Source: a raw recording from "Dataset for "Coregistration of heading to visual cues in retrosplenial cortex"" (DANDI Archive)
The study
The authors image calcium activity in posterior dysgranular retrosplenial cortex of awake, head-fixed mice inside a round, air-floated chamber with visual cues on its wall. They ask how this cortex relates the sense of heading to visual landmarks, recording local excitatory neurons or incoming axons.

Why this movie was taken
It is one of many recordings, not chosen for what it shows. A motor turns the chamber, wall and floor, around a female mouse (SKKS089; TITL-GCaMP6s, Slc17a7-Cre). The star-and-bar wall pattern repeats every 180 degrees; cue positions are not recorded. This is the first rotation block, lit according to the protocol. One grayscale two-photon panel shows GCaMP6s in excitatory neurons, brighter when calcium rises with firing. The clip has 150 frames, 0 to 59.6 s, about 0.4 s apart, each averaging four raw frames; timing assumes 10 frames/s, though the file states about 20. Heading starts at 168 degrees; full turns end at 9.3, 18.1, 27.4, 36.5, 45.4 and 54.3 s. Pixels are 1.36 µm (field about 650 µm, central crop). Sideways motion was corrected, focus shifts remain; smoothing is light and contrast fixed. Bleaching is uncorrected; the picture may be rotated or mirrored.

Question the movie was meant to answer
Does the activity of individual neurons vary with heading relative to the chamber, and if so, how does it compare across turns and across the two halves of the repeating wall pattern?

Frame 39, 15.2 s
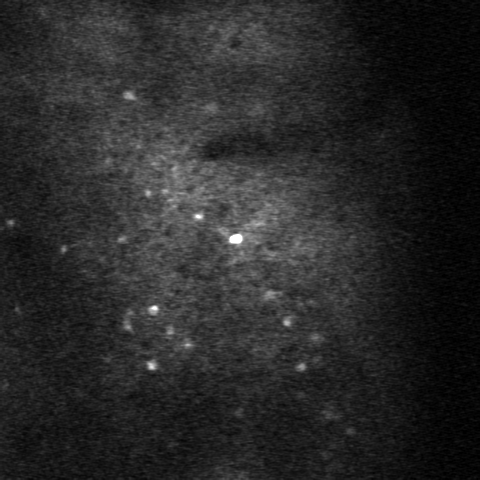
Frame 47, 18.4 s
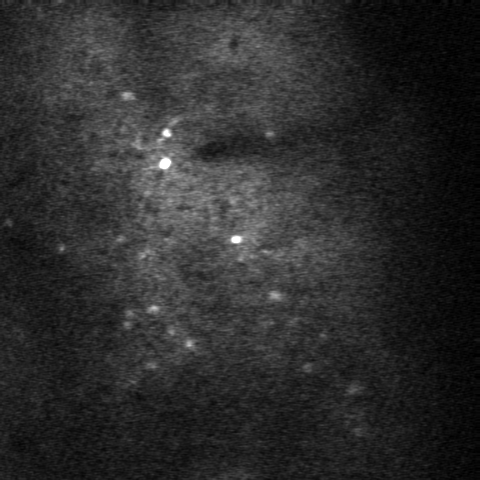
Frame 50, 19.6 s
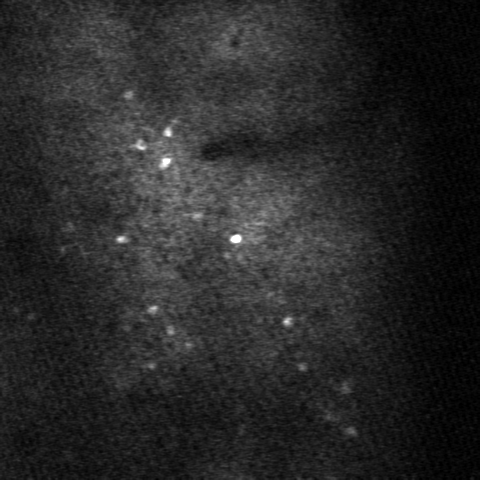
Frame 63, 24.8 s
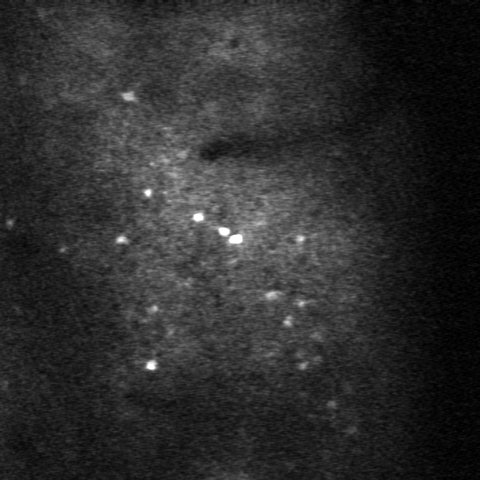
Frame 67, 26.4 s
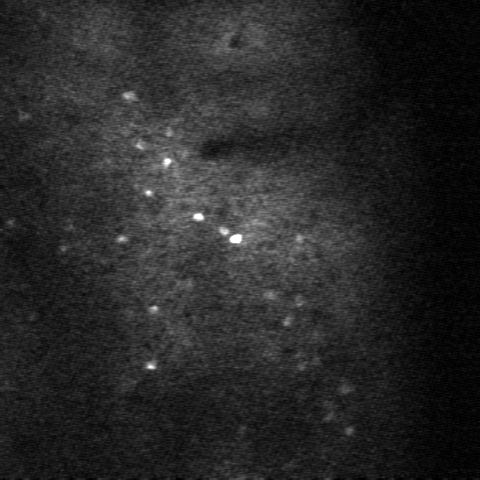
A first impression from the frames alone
The field brightens about once per turn, soon after the half-turn. Seen: groups of weak cells appear together at about 15.2, 24.8, 32.4, 41.2 and 59.2 s, with a background rise in the later ones. From the listed turn times these fall at roughly 240, 260, 200, 190 and 200 degrees, in only one half of the repeating pattern. The notes treat the jumps as a nuisance but do not ask whether they are locked to heading. Possible causes (inference) are a neuropil response to something that occurs once per turn, rotation-locked axial movement, light leaking from the chamber, or a slow arousal or vasomotion rhythm whose period happens to be near the 9 s turn.

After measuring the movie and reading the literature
Whole-field brightenings, only loosely tied to turning
The imaged patch of mouse cortex really does brighten in bursts, but they are irregular, the headings first given were wrong, and a weak preference for one side of the turn was seen in one of six recordings, the one whose chamber also turned unevenly.

What cannot be settled comes first: without pupil, face or paw records, a z-reference, or stationary and dark blocks, the cause of these events is untested.

Retrosplenial cortex in this mouse shows genuine field-wide surges while the chamber turns. Four of the five listed moments are abrupt rises of 22-32% in tissue with active cells excluded; the one at 15.2 s is marginal, and six other surges were left out. The far dark edge moves by at most 8 units while tissue gains 49-105, so light leak is not the cause.

The claimed timing is wrong in degrees and overstated. The first reader appears to have taken angle since the last full turn as heading; the true headings are 54, 62, 8, 359 and 8 degrees. The five chosen moments cluster, but choosing five among as many random moments does as well in at least a fifth of simulations, and all detected rises together reach only p 0.05-0.28.

A looser bias survives. The continuous trace has a once-per-turn component (R2 0.21, p 0.0075; about 0.045 after correction for six movies) and none at twice per turn; headings 0-180 are brighter in 5 of 6 turns covering both halves. But the chamber also turns faster at 60-120 degrees, with the same phase (116 against 117 degrees), so heading and walking demand cannot be separated.

All five other movies show surges; none shows the bias (p 0.53-0.95), including two of the same mouse. Power for an equal bias was only 0.37-0.72 in the three tested. Four of these movies turn evenly and show no speed relation; the fifth turns unevenly and correlates negatively with speed (r -0.38, p 0.05), which counts against speed as a general driver.

Image structure changes in 7 of 8 events, more than I first allowed, so brain movement probably accompanies the surges and could cause some; real calcium rises also change structure.

The best reading, inferred, is irregular movement- or arousal-linked population activity, about 0.6 likely. State-dependent neuropil coherence is known in visual cortex, run-speed correlation in retrosplenial neurons and widespread state-linked populations across cortex. The source paper, in the passages read, subtracts neuropil and does not plot it against heading; its moderate over-representation of the cue direction could yield a small population bias, untested here.

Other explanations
1. Axial or lateral brain movement producing brightness. For: brightness anticorrelates with structural similarity (r -0.69); structure drops in 7 of 8 events; in-plane shifts at 34.0 and 44-46 s. Against: no drop at 51.2 s (+14%); structural similarity itself is not heading-locked (p 0.40); real calcium rises also alter structure. Probability of contributing to some events 0.6; of being the main cause 0.25.

2. True once-per-turn neural signal (heading population imbalance, room or odour cue). For: R2 0.21, p 0.0075; 5 of 6 turns brighter at 0-180; no 180-degree component. Against: 0 of 5 other movies, selection-corrected onsets fail, speed confound at the same phase. Probability 0.1.

3. Light leak. Against: far dark edge -0.6 to +7.8 units against 49-105 in tissue. The +5 to +8 at 18.8, 34.0 and 41-47 s is unexplained but too small. Probability 0.02.

4. Intrinsic rhythm near 9 s. Weak autocorrelation (0.13 at 9.2 s, 0.24 at 17.2 s); other movies have different weak peaks. Probability 0.05.

5. Laser-power or detector-gain change. For: a common brightness ratio near 0.22 in brighter tissue. Against: per-event interquartile ratios differ across the field (for example 0.06-0.22 at 18.8 s) and single cells switch on. Probability 0.05.

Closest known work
Nearest: PMC5519560 (opened in passages): mouse V1, stimulus-independent neuropil modulations highly coherent over at least 200 µm and dependent on brain state; same kind of field-wide neuropil fluctuation, different area, no rotation.
PMC10082791 (opened in passages): same dataset; single-cell heading tuning with moderate over-representation near the cue; no field-wide trace.
PMC7438634 (opened in passages): retrosplenial CaMKII neurons in darkness, 25.9% positively and 17.1% negatively correlated with run speed; supports movement modulation, not a field-wide event or a rotating chamber.
PMC11136495 (opened in passages): mesoscale two-photon, widespread populations linked to walking, whisking and pupil; no heading test.
PMC10238096 (opened in passages): cholinergic and noradrenergic axons track movement and arousal across dorsal cortex; mechanism only.
PMC7318612 (search result only, not opened): z-motion artefacts in awake imaging.
Left as new: only the one-sided once-per-turn bias, seen in 1 of 6 movies and confounded with speed.

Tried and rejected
Light leak (per-event dark-edge test). Grid texture as a motion marker: its bursts have their own widening intervals (about 5, 12.5, 21, 31.6, 45 s) and do not match the events, so it is likely electronic interference (inference). Twice-per-turn locking: none in main. Fixed recruited cell group: not found, with noisy ROIs. ROI-level heading counts (101 of 809 at p<0.05 once per turn, 16 twice per turn) run above chance for once per turn, but ROIs include noise peaks and share the field signal, so they are not independent evidence. Speed as a general driver: 1 of 6 movies positive (main), 1 of 6 negative (rec_16005613, p 0.05), 4 null. Injection control: a heading bump of 0.2 was detected in 87% of runs, 0.1 in 33%, 0.05 in 13%. Checks clamped headings after 58.5 s at 340 degrees; checks onward extrapolate. No correction was made for testing six movies; corrected, p 0.0075 becomes about 0.045.

Processing: four-frame averaging and rigid shifts cannot create 20-30% whole-field rises that last several frames, but axial movement is uncorrected and could. The 60 s excerpt holds 6.5 turns, so the bias can be a sampling accident. Contrast is fixed (0.05% of pixels saturated).

